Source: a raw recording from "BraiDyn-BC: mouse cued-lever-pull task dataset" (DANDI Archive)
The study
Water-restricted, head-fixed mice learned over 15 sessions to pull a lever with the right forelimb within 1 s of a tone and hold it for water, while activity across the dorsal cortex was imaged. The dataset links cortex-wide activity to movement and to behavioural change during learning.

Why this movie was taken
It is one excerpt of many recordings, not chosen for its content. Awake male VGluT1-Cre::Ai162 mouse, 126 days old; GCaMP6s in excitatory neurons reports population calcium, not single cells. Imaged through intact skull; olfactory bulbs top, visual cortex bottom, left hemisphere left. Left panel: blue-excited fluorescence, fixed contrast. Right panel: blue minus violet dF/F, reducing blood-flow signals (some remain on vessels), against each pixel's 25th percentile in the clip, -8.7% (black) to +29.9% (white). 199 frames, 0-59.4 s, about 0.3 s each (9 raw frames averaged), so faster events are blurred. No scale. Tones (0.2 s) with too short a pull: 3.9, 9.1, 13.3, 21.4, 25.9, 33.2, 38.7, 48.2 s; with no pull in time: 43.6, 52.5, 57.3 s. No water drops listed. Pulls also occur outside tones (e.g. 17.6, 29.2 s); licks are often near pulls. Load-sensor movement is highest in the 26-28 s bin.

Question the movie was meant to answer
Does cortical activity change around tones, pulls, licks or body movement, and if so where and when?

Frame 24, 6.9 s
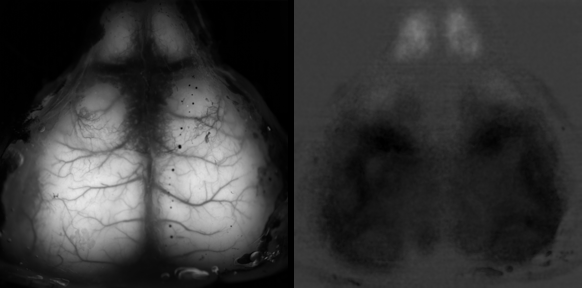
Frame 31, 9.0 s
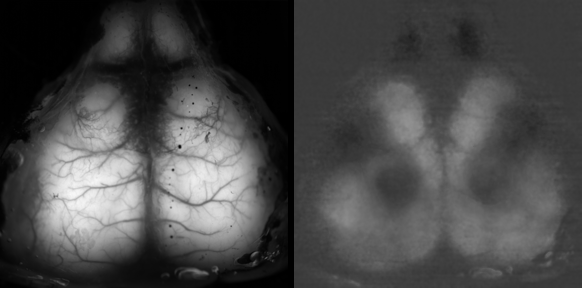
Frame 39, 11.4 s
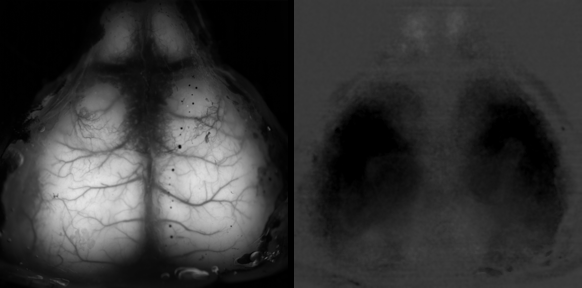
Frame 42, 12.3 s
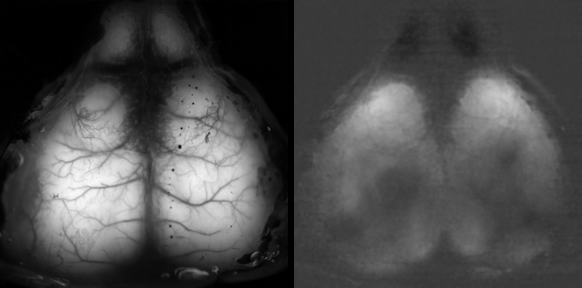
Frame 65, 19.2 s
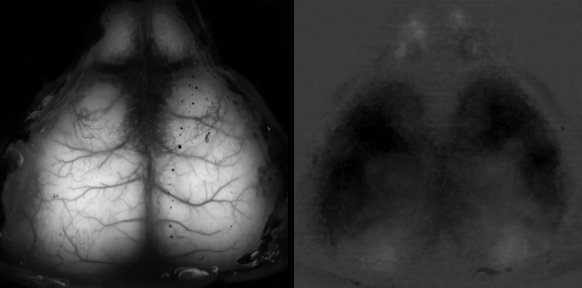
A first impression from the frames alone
Deep cortical lows follow the end of a lick or pull bout by about 1-2 s, and no comparable low appears after the tone with no response. The lows at 6.9, 11.4, 19.2, 28.8, 35.7 and 50.7 s come about 1.1-1.6 s after the last pull or lick listed in the notes (5.6, 9.9, about 17.7, 27.4, 34.6, 49.1 s). The 41.7 s low comes about 2 s after its bout. The untimed 17.6 s pull gives one too, so a tone is not needed. After the 52.5 s tone, with no pull or lick, the sampled frames stay high through 57.6 s. Falls in uncorrected fluorescence make most lows real calcium falls. Inference: movement offset may trigger a cortical down-shift, for example withdrawal of arousal or thalamic drive, recurrent inhibition after the burst, or a signal that no water came, since every listed trial failed. Slow GCaMP6s decay alone should return calcium to reference, although the reference here is a 25th percentile, so part of the undershoot is only relative.

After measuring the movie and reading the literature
One mouse's cortex dips after movement bouts end
In one mouse on two training days, calcium activity across most of the top of the brain usually dipped about one and a half seconds after it stopped pulling a lever or licking and then recovered, with or without water; but three other mice did not show such a dip above chance, and similar lows followed tones with no recorded pull or lick.

What goes against the claim comes first. The full dip, below both the level before the bout and the level after it, is above chance only in this mouse: 10 of 11 bouts here and 7 of 10 on day 10. Three other mice gave 7/15, 4/13 and 4/10, no more than chance. And in the same mouse on day 4, with no detected pulls or licks, lows followed missed tones (1.05% against 3.28 expected, P=0.003). So the lows are not specific to pull or lick offset, and the second half of the reader's title fails. In this clip itself only one tone was truly unanswered.

What is seen: about 1.6 s after this mouse stops pulling and licking, most of its dorsal cortex goes dark, stays below its lowest quarter for 0.6-1.7 s, and recovers. Activity 1.2-2.1 s after offset is -1.55%, against +4.86% for jittered offsets, and all 24 of the lowest frames lie in the post-offset window. The reader missed the deepest low and one after licks alone. The dip is strongest in lateral motor and barrel cortex, weak in visual cortex, and reversed in the olfactory bulb. In the other mice activity is lower after offset than at jittered times (p=0.02-0.05), but a simple return to rest could give that.

The display did not make it: frame averaging and the percentile baseline cannot create a one-second dip, and uncorrected blue shows the same. Blood flow has the right delay, but the inferred violet signal changes little at the troughs. Rewarded bouts dip like unrewarded ones (5 of 6 and 4 of 4 on day 10), so a 'no water' signal is not required.

Trough time follows bout end more than bout start: slope on duration 0.77+/-0.08 outside this clip, n=27, though the search window favours this result. A behaviour-paced rhythm remains a live rival: troughs after calcium peaks here are no deeper than in phase-randomised surrogates (p=0.27).

The cause is untested. A down-shift as brief arousal or movement ends is most likely; unrecorded twitches could explain the day-4 lows. Deciding it needs face and pupil video, passive movement and whole sessions, none available here.

The source paper describes onset-aligned recovery to or slightly above baseline; its Fig. 7 could not be viewed. The nearest known result is a cortex-wide drop below rest when motorized walking stops (PMC10120783). What is left as new is a similar dip after self-paced pulls and licks, in one mouse.

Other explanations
1. Missing-water signal: not required. On day 10, 5 of 6 rewarded bouts dip below -1.5% and so do 4 of 4 unrewarded. About 5%.

2. Haemodynamics: the delay fits blood volume. Implied violet change at troughs is -1.2 to +2.2% with mixed sign, and rescaling does not remove the dip; violet was inferred by subtracting panels, raw violet not seen. About 10%.

3. Ongoing or behaviour-paced rhythm, or ordinary rebound after a large peak: main-clip peak-triggered troughs are not deeper than phase-randomised surrogates (p=0.27), nor in 3 other movies; day 10 and rest are (p=0.004 each). Autocorrelation has a trough at 2.4 s and a peak at 4.5 s, and tones come 3-4 s after trials, so recovery may include anticipation. Against: depth unrelated to peak height (rho 0.09, n=10). About 25%.

4. Plain return to rest or indicator decay: rejected for mouse #85 by the post-dip recovery, but not excluded for the other three mice.

5. Projection, averaging, excerpting: 9-frame averaging smooths and shifts timing by at most about 0.3 s but cannot create a 1 s dip; the 25th-percentile baseline sets only the zero and does not affect pre/trough/post; no temporal high-pass filter is described for the movie, so filter undershoot is unlikely. Black clipping affects up to 25% of pixels, making lows look flatter; no duplicated frames. One-minute excerpts can make a rhythm look locked; only whole sessions can exclude that.

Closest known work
PMC10120783 (opened by passages), nearest: wide-field Ca imaging of Thy1-GCaMP6f mice on a treadmill. On motorized stopping, activation across cortex dropped 'to levels lower than those at rest', and in the 3 s post-stop there were large decreases, most in lateral M1 and medial M2. Same: cortex-wide fall after movement ends, strong in lateral motor cortex. Differs: locomotion; spontaneous stopping instead kept or raised anterior M2. Left as new: a similar dip after self-paced pull/lick bouts, in one mouse.

PMC9671502 (opened by passages): self-initiated lever pulls; oscillations 'likely enforced by repetitive and stereotyped recent lever pulls', negative phase before pulls. It supports the rhythm rival. Differs: aligned before pulls.

PMC10238096 (opened by passages): cholinergic and noradrenergic axons aligned to whisking/walking onset and offset; makes arousal withdrawal plausible. Differs: axons.

PMC8285666 (opened by passages): transient cue-evoked suppression of orofacial cortex. Differs: local, before movement.

PMC7332290 (opened by passages): licking-evoked mesoscale signals; no post-lick undershoot in passages read.

PMC13326863 (not opened; abstract): brief whisking events with whole-body twitches, including sound-evoked movements; a lead for the day-4 tone lows.

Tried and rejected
- Full-dip test in other mice: negative (7/15, 4/13, 4/10).
- Trough minus recovery by circular shift: main p=0.008, #129 0.012 (n=5), rest 0.04, day 10 0.084, #122 0.16.
- Mean-minimum circular test: #129 p=0.09, #122 p=0.125.
- Day 10 low frames: 13/17 in the post-offset window; others 8/11, 6/10, 11/14.
- In mouse #122 only 58% of cortical pixels were below their median after offset; 100% in the other four movies with bouts.
- Onset alignment: no significant dip in the main clip's mean-window test, although the minimum test was significant for onset too.
- Peak-triggered surrogates: not beyond a linear process in 4 of 6 movies.
- Burst-size scaling of the dip: none.
- Violet rescaling/regression: does not remove the dip.
- Load sensor in 2 s means is too coarse; no video here.
- The 1.2-2.1 s window was chosen after seeing the main clip, so its p values are optimistic; p values are not corrected for the number of tests.

